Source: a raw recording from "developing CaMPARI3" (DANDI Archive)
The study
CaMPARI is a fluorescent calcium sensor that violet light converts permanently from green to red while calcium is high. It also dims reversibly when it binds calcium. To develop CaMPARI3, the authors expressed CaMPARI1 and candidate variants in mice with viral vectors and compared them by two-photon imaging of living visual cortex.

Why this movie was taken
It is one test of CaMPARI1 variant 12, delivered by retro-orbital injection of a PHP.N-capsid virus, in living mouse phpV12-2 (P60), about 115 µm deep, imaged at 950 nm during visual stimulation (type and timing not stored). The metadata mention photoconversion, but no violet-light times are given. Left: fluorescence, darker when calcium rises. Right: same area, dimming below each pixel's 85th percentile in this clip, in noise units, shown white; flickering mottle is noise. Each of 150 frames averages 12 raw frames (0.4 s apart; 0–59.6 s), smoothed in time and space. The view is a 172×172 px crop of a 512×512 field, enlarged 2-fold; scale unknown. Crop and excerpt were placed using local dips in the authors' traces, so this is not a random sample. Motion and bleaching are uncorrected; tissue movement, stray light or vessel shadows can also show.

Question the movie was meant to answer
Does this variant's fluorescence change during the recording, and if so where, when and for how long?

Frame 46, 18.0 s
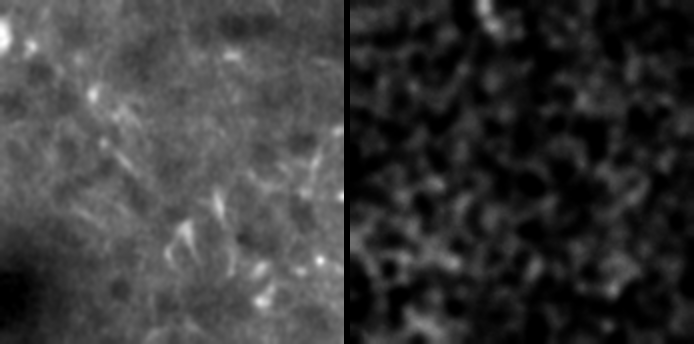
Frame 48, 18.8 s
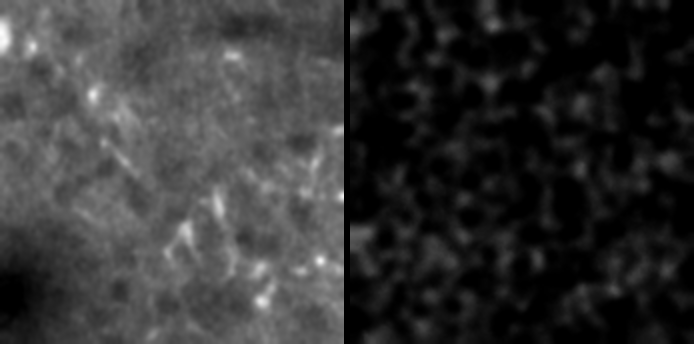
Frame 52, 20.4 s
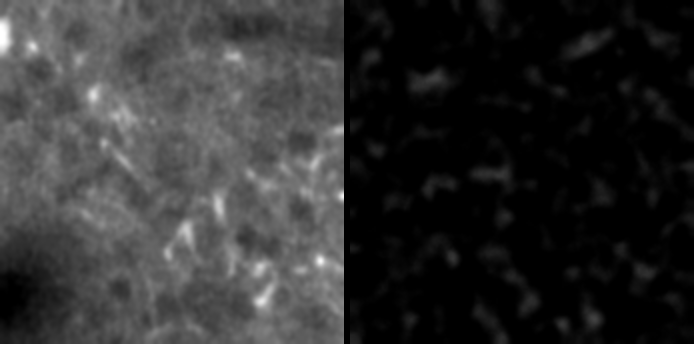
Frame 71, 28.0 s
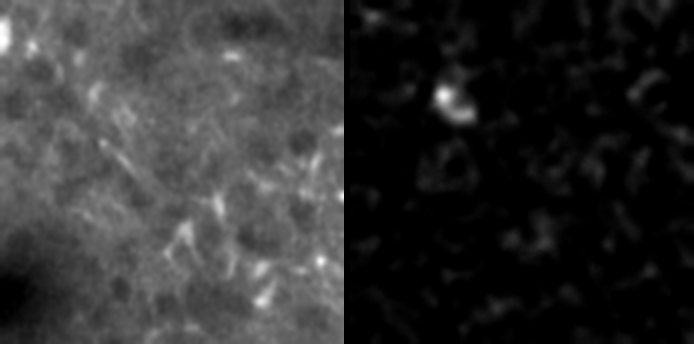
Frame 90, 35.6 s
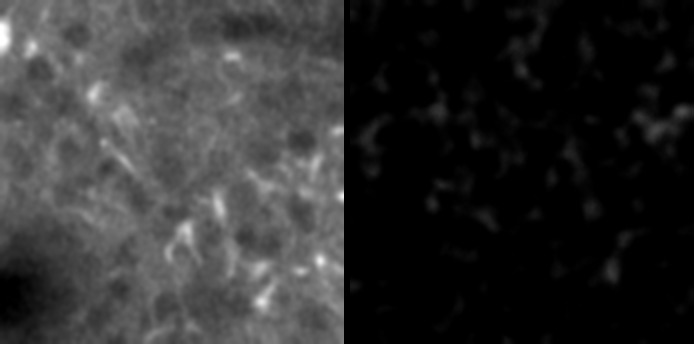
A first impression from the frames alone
A bright structure dims by about 10% as a crescent and recovers in place over several seconds while the neuropil stays bright. Seen: a compact spot over the upper clump at 27.2 s becomes a crescent at 28.0 s, still shows at 28.8 s, and is weak by 30.4 s. The field is otherwise nearly quiet and nothing shifts. The notes measured about 10% depth, half recovery near 30.6 s and return by about 34 s. Established: CaMPARI dims reversibly with calcium. Inference: this is a calcium rise in a dendrite or in a thin shell of cytoplasm grazed by the plane. It is the clearest evidence in the clip that variant 12 reports activity. The crescent shape, rather than a disc or line, leaves the compartment unknown.

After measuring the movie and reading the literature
A small bright structure dims briefly and recovers
In one recording from living mouse visual cortex, one small bright structure darkened by about 10-14% for roughly four seconds and came back; this is most likely a calcium rise in a cell, because the sensor dims when calcium rises, but a tiny movement of that structure alone is not ruled out.

What cannot be tested comes first. There is one clear event, at one site, in one movie. There is no calcium-insensitive control, z-stack, second colour or stimulus time, so calcium as the cause and the cell compartment are inferred.

The observation holds. A small bright clump starts to darken near 26.4 s, is darkest at 28.0 s, half recovers by 30.8 s and is back by 33.6 s. It loses 10-12% over a small disc and about 14% at its peak pixel, while tissue 15-24 pixels away changes by 0.1%. A weaker arc joins it to the next clump. Together they form a 164-pixel patch, against at most 31 pixels in 17 windows at other times. None of 44 other bright structures ever falls more than 8% below its own baseline.

Could processing have made it? The crop and excerpt were selected for a dip, so its presence says nothing about frequency. Averaging 12 frames and smoothing over 0.4 s cannot create a four-second dip, but would turn fast jitter into blur. Spatial smoothing enlarges the patch in the right panel. Contrast was fixed and the site was not clipped.

Field movement and focus fail as explanations: the crop moves at most 0.06 pixels and eight other bright structures stay within -2.2% to +0.8%. Movement of this structure alone is harder to dismiss. A shift-plus-blur model explains 72% of the clump change, above its nulls; a single dimming term explains 90%. The arc favours dimming, and the neighbouring clump favours neither. Nothing nearby brightens.

The clump also dims by 5-7% three more times. Two of three are the deepest of 45 sites in their windows; the one at 46-48 s matches other sites and a field-wide fall. Regression on the rest of the field can absorb the other two, perhaps by overfitting, so repetition is suggested, not shown.

Best explanation (about 75%): a calcium rise in a small labelled structure, seen by the sensor's ordinary dimming. Local dips occur in 5 of 5 other movies, all chosen for dips. Measured alike, this dip (-14% at its peak pixel) is shallower than in four of the five (-16 to -19%). It is the clearest event in its clip, not the best evidence for variant 12. Dendrite, grazed soma, two structures and astrocyte all remain open; a difference in recovery time between parts did not survive resampling.

The nearest paper opened, PMC9871923, reports the same kind of dimming in V1 cell bodies with CaMPARI1, median peak -0.105. What remains new is one example at a small structure with this variant: real, expected and of low interest.

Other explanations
1) Axial or local displacement of this structure alone, about 15%. For: 72% of the clump patch change fits shift-plus-blur; clump and neighbour patches shift about 0.25 px. Against: one dimming term fits better (90%); nothing brightens nearby; other bright spots and the process about 35 px away are unchanged.
2) Haemodynamics, shadow or stray light, about 5%. Against: field -0.16% during the event. It is a fair explanation for part of the 46-48 s dip.
3) Noise or selection, about 2%. For: crop and excerpt were placed on a dip. Against: 164 px versus at most 31 px; 0 of 44 other sites matched.
Within the calcium reading, not separated: dendrite, grazed soma, two neighbouring structures, astrocyte. The main half-depth patch is the smallest of six movies (54 px; others 91-370), which suits a small part, but by the right-panel measure it is 240 px against 264-628, so size does not settle it. A soma-ring fit was negative.
Bleaching or violet conversion does not fit a full return.

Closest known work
Nearest: PMC9871923 (opened). Same: green CaMPARI dimming in mouse V1, 950 nm, 512x512, 30 frames/s; median peak -0.105 for CaMPARI1. Differs: segmented cell bodies, parent sensors, stimulus-locked averages. Left as new: only one event at a small structure with variant 12.
PMC6202339 (opened, passages): CaMPARI2, with V1 fluorescence changes in neurons. Differs: sensor and cell-level readout.
PMC10570384 (opened, passages): CaMPARI snapshots in freely moving mice; the hits do not address subcellular dimming.
PMC7235013 (abstract only): SynTagMA, synapse-targeted photoconversion rather than dimming.
I did not read these papers in full, so I cannot say none shows a dendrite.

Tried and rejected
Withdrawn from my first version: neighbour recovers 2 s sooner, hence two compartments (interval includes zero); all later dips as repeats (one of three fails); 12 px null maximum (31 px when corrected).
Soma ring: best radius was the smallest tried.
Clump leading the arc: half-fall times equal at 26.8 s.
Nuisance regression: components after the first hold 2-4% of variance each; they do not predict the main event (+4.3% at most against -13.7%) but do predict the 131-140 dip (-7.8 of -8.3%) and much of the 90-96 dip (-8.0 of -10.1%) at 20 components, which weakens the repeats or shows overfitting.
Physical size: no scale stored, none claimed.

